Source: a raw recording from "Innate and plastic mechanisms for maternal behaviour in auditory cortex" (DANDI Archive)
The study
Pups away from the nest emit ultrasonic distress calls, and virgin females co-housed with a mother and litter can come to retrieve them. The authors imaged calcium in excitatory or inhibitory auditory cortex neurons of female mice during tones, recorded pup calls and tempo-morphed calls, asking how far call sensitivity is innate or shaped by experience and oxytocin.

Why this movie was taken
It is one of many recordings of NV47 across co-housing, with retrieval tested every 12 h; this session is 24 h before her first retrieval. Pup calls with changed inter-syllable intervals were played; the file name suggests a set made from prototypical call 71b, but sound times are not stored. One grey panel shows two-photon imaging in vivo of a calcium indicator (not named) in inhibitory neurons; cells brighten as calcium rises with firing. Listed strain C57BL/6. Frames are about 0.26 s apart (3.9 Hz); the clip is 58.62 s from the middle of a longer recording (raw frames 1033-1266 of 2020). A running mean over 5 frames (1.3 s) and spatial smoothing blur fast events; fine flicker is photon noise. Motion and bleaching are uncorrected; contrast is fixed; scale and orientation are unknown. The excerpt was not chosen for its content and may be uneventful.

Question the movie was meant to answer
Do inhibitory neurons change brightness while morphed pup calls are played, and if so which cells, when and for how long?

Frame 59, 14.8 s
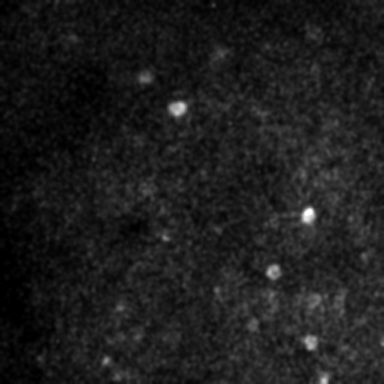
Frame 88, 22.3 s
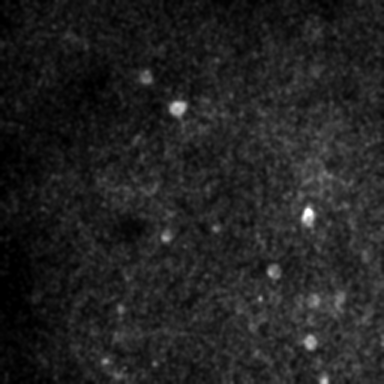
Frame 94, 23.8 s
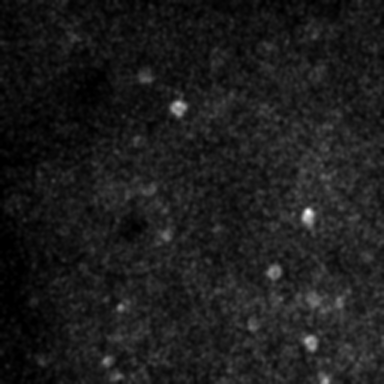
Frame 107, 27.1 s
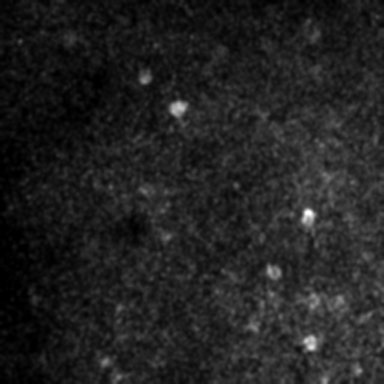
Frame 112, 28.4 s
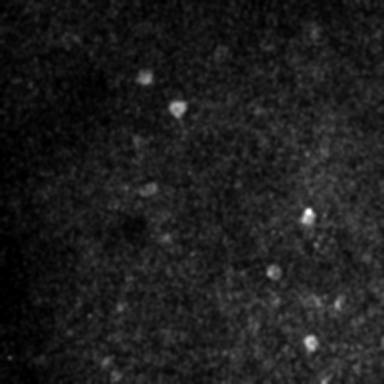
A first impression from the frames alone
Interneuron neuropil brightens in brief, nearly regular pulses that most somata do not follow. Seen: the diffuse signal rises and falls within about 1-2 s near 12, 22, 27, 33, 43, 53 and 57.6 s, which fits a grid of about 5 s. The round soma hardly changes during the pulses, and the second-brightest soma follows only weakly. Known: neuropil pools the calcium of many dendrites and axons, so it can report population drive that single somata do not show. Inference: a timed input, possibly the sound trials, may engage interneuron processes or unseen out-of-focus cells more reliably than the somata in this plane. Movement, arousal or a periodic light or gain change are rival causes.

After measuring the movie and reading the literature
Interneuron background glow pulses on a fixed beat
In one mouse's hearing cortex, the diffuse glow from inhibitory neurons brightens for about 1-2 seconds on a 5.1-second beat that is probably, but not provably, the sound-playback schedule; whether the cell bodies stay out of it cannot be settled from this one-minute clip.

The first reader saw the diffuse background among inhibitory neurons brighten about every 5 s while most cell bodies did not. The pulses are real: seven large picked peaks of 9-39% over median and one at 2 s. The image does not move with them. At the largest pulse the vessel and unlabelled edge gain about 3 units and dense neuropil about 200, and the maps differ between pulses, so a light leak or gain change does not explain them.

Sound times, running and whisking are not available, so the cause cannot be tested directly. What can be tested is the beat. Ten of 11 positions on a 20-frame grid (5.12 s) show a rise, though some are tiny. Shuffling intact pulses gives p=0.001 after correction for scanning periods, and the beat survives removal of the two largest pulses and is present in both halves. The running mean alone does not make it. Peak times alone are weaker: with a free period p=0.14. A second mouse hearing tones shows the same period and phase in 11 of 11 positions, an independent test since I chose the grid from the first movie. Recording lengths of the pup-call files also fit 20-frame trials (record; my arithmetic), but the tone file's length does not.

Against this, none of the four other pup-call movies clearly locks. One is borderline, and a clear negative comes from the same mouse at the same stage, with the same averaging. I put sound-evoked activity at about 70%; spontaneous events must also occur.

The contrast with cell bodies is weaker than stated. With full neuropil subtraction 4-5 of 38 somata lock and their mean does not, against 22 of 40 same-radius neuropil patches. With subtraction at 0.7, eight lock (two after multiple-test correction) and the mean does too (p=0.04). In the tone movie 24 of 83 fully corrected somata lock, as does their mean. The second-brightest soma, called weak by the reader, rises 86% at 33 s. So neuropil is the more reliable signal here, but somatic silence is not shown.

More reliable neuropil than soma responses are established in visual cortex (PMC5519560), and interneuron-only neuropil as a population readout in striatum (PMC6338468). What is left as new is the setting. The source paper was not readable. The smoothing blurs onset and width, and two-photon background pools processes with defocused cells, so the structure that carries the pulse is untested. The practical gains are a likely trial clock and a warning that the subtraction factor can decide whether inhibitory somata appear to respond.

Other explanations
1. Spontaneous or arousal-linked synchronous events that happen to be regular: about 18%. For: 3 of 5 other movies have strong unlocked neuropil events, and one more is borderline. Against: pulse-shuffle p=0.001 after scan correction and the phase match with NV33.
2. Sound-triggered startle, whisking or arousal rather than an auditory response: about 8%. For: no behaviour record. Against: no frame displacement with pulses, which does not exclude facial movement.
3. Light leak, detector offset or gain on the trial clock: about 3%. Against: vessel and dark edge nearly flat, maps and somata differ.
4. Haemodynamics or focus change: about 1%. Against: 1-2 s local rises, vessel patch unchanged by eye; no direct z measurement was possible.
For the soma contrast, the rival is analysis choice and low power: 11 trials, somata with activity of their own, and a result that turns on the subtraction factor. I hold this at least as likely as a true dissociation.

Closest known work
PMC5519560 (opened), the nearest: mouse V1, two-photon; neuropil responses to gratings are stronger and more reliable than in adjacent somata and correlated over at least 200 um. Same: neuropil more reliable than somata. Differs: visual, non-selective label, interneurons excluded from analysis. Left as new: only the setting, i.e. inhibitory-neuron label, auditory cortex, probable sound clock.
PMC6338468 (opened): cholinergic-interneuron-only label in striatum; synchronous neuropil bursts read out collective spiking. Same: interneuron-restricted neuropil as population signal. Differs: striatum, microendoscope, not sound.
PMC10345144 (opened, neuropil passages) and PMC7331716 (opened, neuropil passage): auditory cortex; neuropil subtracted at 0.8 and 0.9.
PMC8387235 (opened): co-housed virgins, pan-neuronal photometry in auditory cortex rises before retrieval onset; not inhibitory-specific.
PMC4460767 (not opened, abstract): VIP-neuron sensory responses in V1 and A1.

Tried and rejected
Rejected as causes: frame motion, additive offset, global gain, the running mean alone, and one or two dominant pulses. Narrowed: the claim that somata do not follow, because at subtraction 0.7 the mean soma trace does lock (p=0.04). Failed to repeat: 3 of 5 other movies, one borderline. Equal 5-frame averaging of the 3-frame movies does not restore locking (p=0.08, 0.49, 0.16). No five-trial cycle was evident by eye in 11 amplitudes; trial order is unknown. Processing limits: running mean and 1.1 px smoothing blur onset and width, out-of-focus light is pooled with processes, and 230 of 2020 frames give only 11 trials.

